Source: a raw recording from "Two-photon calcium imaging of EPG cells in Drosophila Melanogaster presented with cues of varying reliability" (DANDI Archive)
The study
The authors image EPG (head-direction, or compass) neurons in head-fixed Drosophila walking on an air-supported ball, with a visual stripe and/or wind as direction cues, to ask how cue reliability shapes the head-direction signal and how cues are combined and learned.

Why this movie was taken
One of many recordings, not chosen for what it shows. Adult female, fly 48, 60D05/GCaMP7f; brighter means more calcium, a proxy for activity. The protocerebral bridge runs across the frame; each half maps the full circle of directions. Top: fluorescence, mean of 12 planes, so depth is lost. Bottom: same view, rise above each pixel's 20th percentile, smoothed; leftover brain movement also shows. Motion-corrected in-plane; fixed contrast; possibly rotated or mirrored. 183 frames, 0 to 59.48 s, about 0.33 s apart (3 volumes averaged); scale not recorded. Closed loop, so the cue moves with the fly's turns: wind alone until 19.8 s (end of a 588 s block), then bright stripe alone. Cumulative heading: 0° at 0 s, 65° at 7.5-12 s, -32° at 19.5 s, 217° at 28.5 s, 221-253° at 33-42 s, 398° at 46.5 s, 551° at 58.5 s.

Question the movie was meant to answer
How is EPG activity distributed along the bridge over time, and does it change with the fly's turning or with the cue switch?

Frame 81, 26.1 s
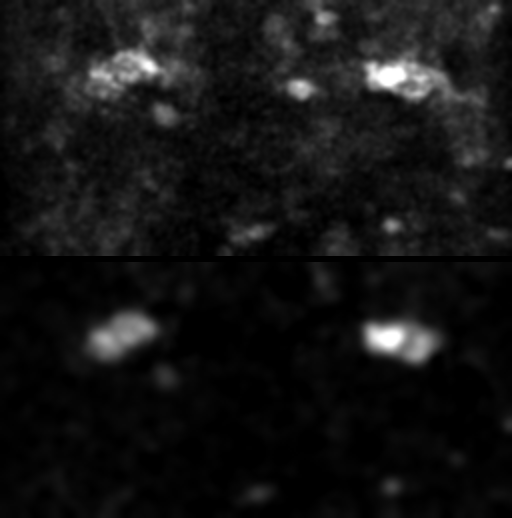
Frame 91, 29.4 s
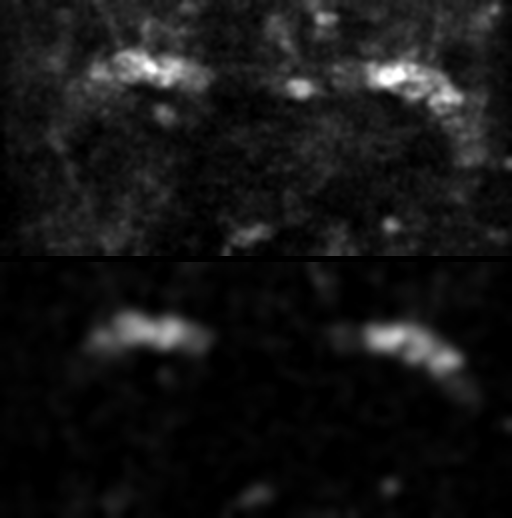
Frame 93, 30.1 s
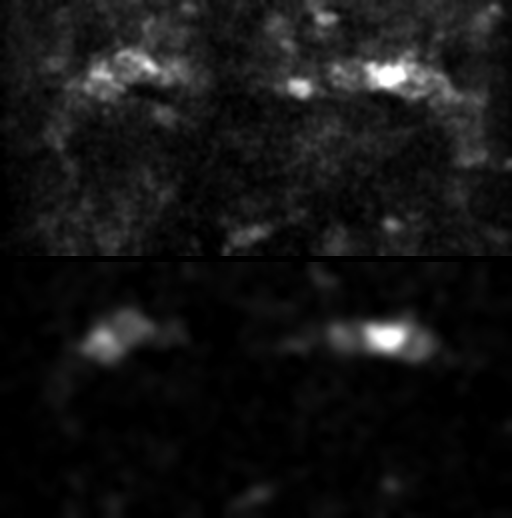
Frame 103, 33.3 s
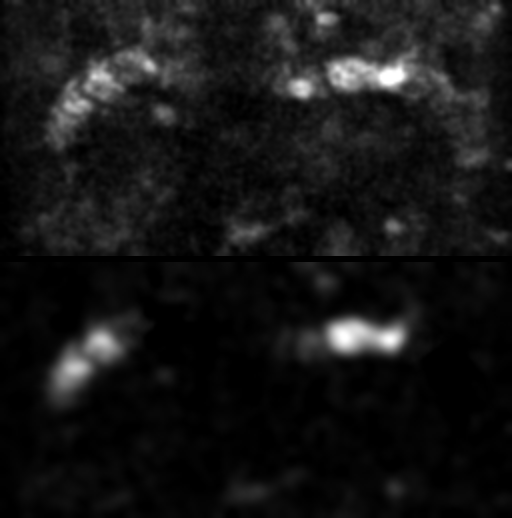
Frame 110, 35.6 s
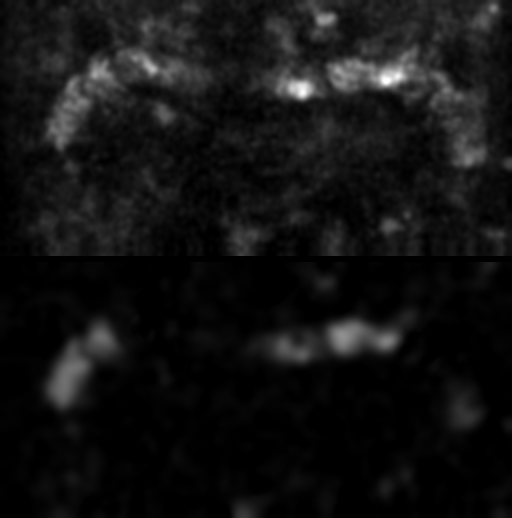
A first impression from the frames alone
The compass falls far behind a fast turn, then catches up while the fly barely turns. From 25.5 to 28.5 s heading rises 119°, yet the frames show the bump nearly parked until 28.8 s. From 30 to 42 s the bump travels about three glomeruli and begins to wrap, although heading changes far less, and the handover at 39-40.5 s occurs while recorded heading falls. The pattern repeats on a smaller scale: heading rises 116° between 52.5 and 54 s, and much of the bump's advance comes later (54.6-58.2 s) with heading flat. GCaMP7f lag is too short to explain delays of several seconds. Slow anchoring to the stripe, or a mismatch settled by competing inputs, are inferences.

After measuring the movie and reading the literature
Fly compass lags a turn, then catches up
In one fly, shortly after its direction cue changed from wind to a bright stripe, the brain's compass signal moved too little during a fast turn and later shifted by about 95 degrees over nine seconds while the fly's net heading barely changed, but the cause is untested and across six flies such shifts did not generally bring the compass closer to its usual alignment.

What could not be tested comes first. Whether the stripe pulls the compass needs darkness, full-rate heading or a cue perturbation, and none is in these files. The tests that could be run do not support a general pull: across 6 flies, mismatch shrank in 11 of 23 near-still windows, which is chance, and in this movie mismatch does not predict bump movement (p=0.78).

EPG neurons hold the fly's sense of direction as one bump of activity, duplicated in the two halves of the protocerebral bridge. I unrolled the bridge and decoded bump angle in every frame. The described event is there. From 25.5 to 28.5 s heading rose 119° and the bump 18°. From 33 to 42 s heading changed by -16° and the bump by +98°. Six decoders gave 77 to 102°, and both halves agree. A smaller episode followed the turn at 52.5-54 s, but its later advance falls from 63° to 26-31° if longer imaging lags are assumed. The bump was not sluggish in general: it followed heading dips near 24 and 29.4 s. Its late advance was stepwise, and part of the 30-42 s travel belongs to a real 82° turn.

Projection over 12 planes and averaging of three volumes blur but cannot move the bump about two glomeruli in both halves; background structures shift by at most 2.5 px. Hidden turns between samples cannot alter net heading.

How common is it? Of 13 turns of at least 100° in 3 s across 6 flies, the bump fell at least 60° short in 5 or 6, depending on lag. In only 1 or 2 did it then recover half the shortfall while heading stayed near still; one is this movie, the other, in fly 49, is at threshold. Fly 50 lagged more and recovered little. The main 33-42 s episode is not scored by this rule, because heading kept rising first.

The best reading, inferred, is incomplete response to turns plus slow offset wandering. Shifts of 125° or more within 9 s occur in 4 of 5 other movies (one with a weak bump), and in fly 55 the bump moved about 100° under a bright stripe at nearly fixed heading. On the other side, the 33-42 s creep was rare in a drift null (0.015%), though chosen after the fact, and a model with correction fits this block better. Three of 12 blocks showed mismatch-dependent movement, one of them in wind. An uneven map may cause the stalls, which share one bump position, but not the creep.

The nearest result is slow realignment to a shifted cue in mice (PMC10060160); the source paper treats mismatch per block. What is left is one fly's clear example, with an untested cause.

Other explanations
(1) Static uneven map of heading onto bridge: for, both stalls are near the same bump phase (about 90-100°) and heading range; against, at headings 221-253° the bump goes from about 130° to 225°, so it cannot explain the creep. 20% as main cause of the lag. (2) Ball-tracking error or LOWESS smoothing: an over-read turn would move the stripe without matching self-motion; smoothing cannot make a 9 s mismatch; tracking error not testable. 10%. (3) Indicator delay: fast tracking of the 24 and 29.4 s dips and best lag about 0.5 s speak against. Under 2%. (4) Decoder bias from bright glomeruli: six normalisations and both halves agree. Under 5%. (5) Projection, averaging, motion: the mean of 12 planes and the average of 3 volumes (about 0.33 s) could blur or dim glomeruli but cannot carry a bump about two glomeruli over 9 s in both halves; background shift at most 2.5 px. The 60 s excerpt leaves offset history unknown and the 1.5 s heading samples limit timing. Under 3%. (6) Competition between the stripe and self-motion or an earlier wind-based map: compatible, untested. (7) Correction to the block-mean offset as a general rule: 11 of 23 still windows, not supported, though the mean offset is a poor stand-in for the true cue target.

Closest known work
Nearest: PMC10060160 Ajabi et al. (opened): mouse head-direction population realigns to a shifted cue by continuous rotation over seconds, fast or slow. Same: gradual realignment. Differs: mouse, imposed cue shift, 42 sessions, cause controlled. PMC12321575 (opened): same dataset; block-wise offset variability and slow sharpening after a cue appears; no single-event account in the parts read. PMC5440168 (opened): fly EPG tracks heading with drift and larger low-frequency shifts, in darkness; no stripe there. PMC11537979 (opened): darkness; drift while standing peaked at zero, variable integration gain between flies; main movie adds a stripe, but fly stillness here is known only as net heading. PMC9286743 (opened): model with poorer integration at high angular velocity. PMC12724720 (opened): offset variable in darkness, consistent with a cue. Left as new: only one fly's time-resolved example under a stripe just after a wind-to-stripe switch.

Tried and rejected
Fixed lag -3 to 6 s: no multi-second delay. Six decoders, half-bridges and decoding lags 0-1.5 s: 33-42 s robust (93 to 105° by lag), 54-58.5 s falls from 63 to 26°. Mismatch regression with no-correction null in 12 blocks: 3 of 12 below p=0.05, uncorrected (fly 49 wind p=0.002, fly 49 stripe p<0.001, fly 50 stripe p=0.025); 9 of 12 not, including both main blocks (wind p=0.93, stripe p=0.78). Still windows: error-drift rho per block from -0.12 to 1.0 on very few overlapping windows (0.93 in fly 59 wind, 1.0 in fly 55 stripe); pooled non-overlapping 11 of 23 shrink. Null simulation: the 25.5-28.5 s lag alone has 10% probability, so it is not rare; creep 0.015%, post hoc. Uniform turn rule: 1-2 of 13 lag then recover while near still. Not runnable here: darkness control, full-rate heading, cue perturbation.

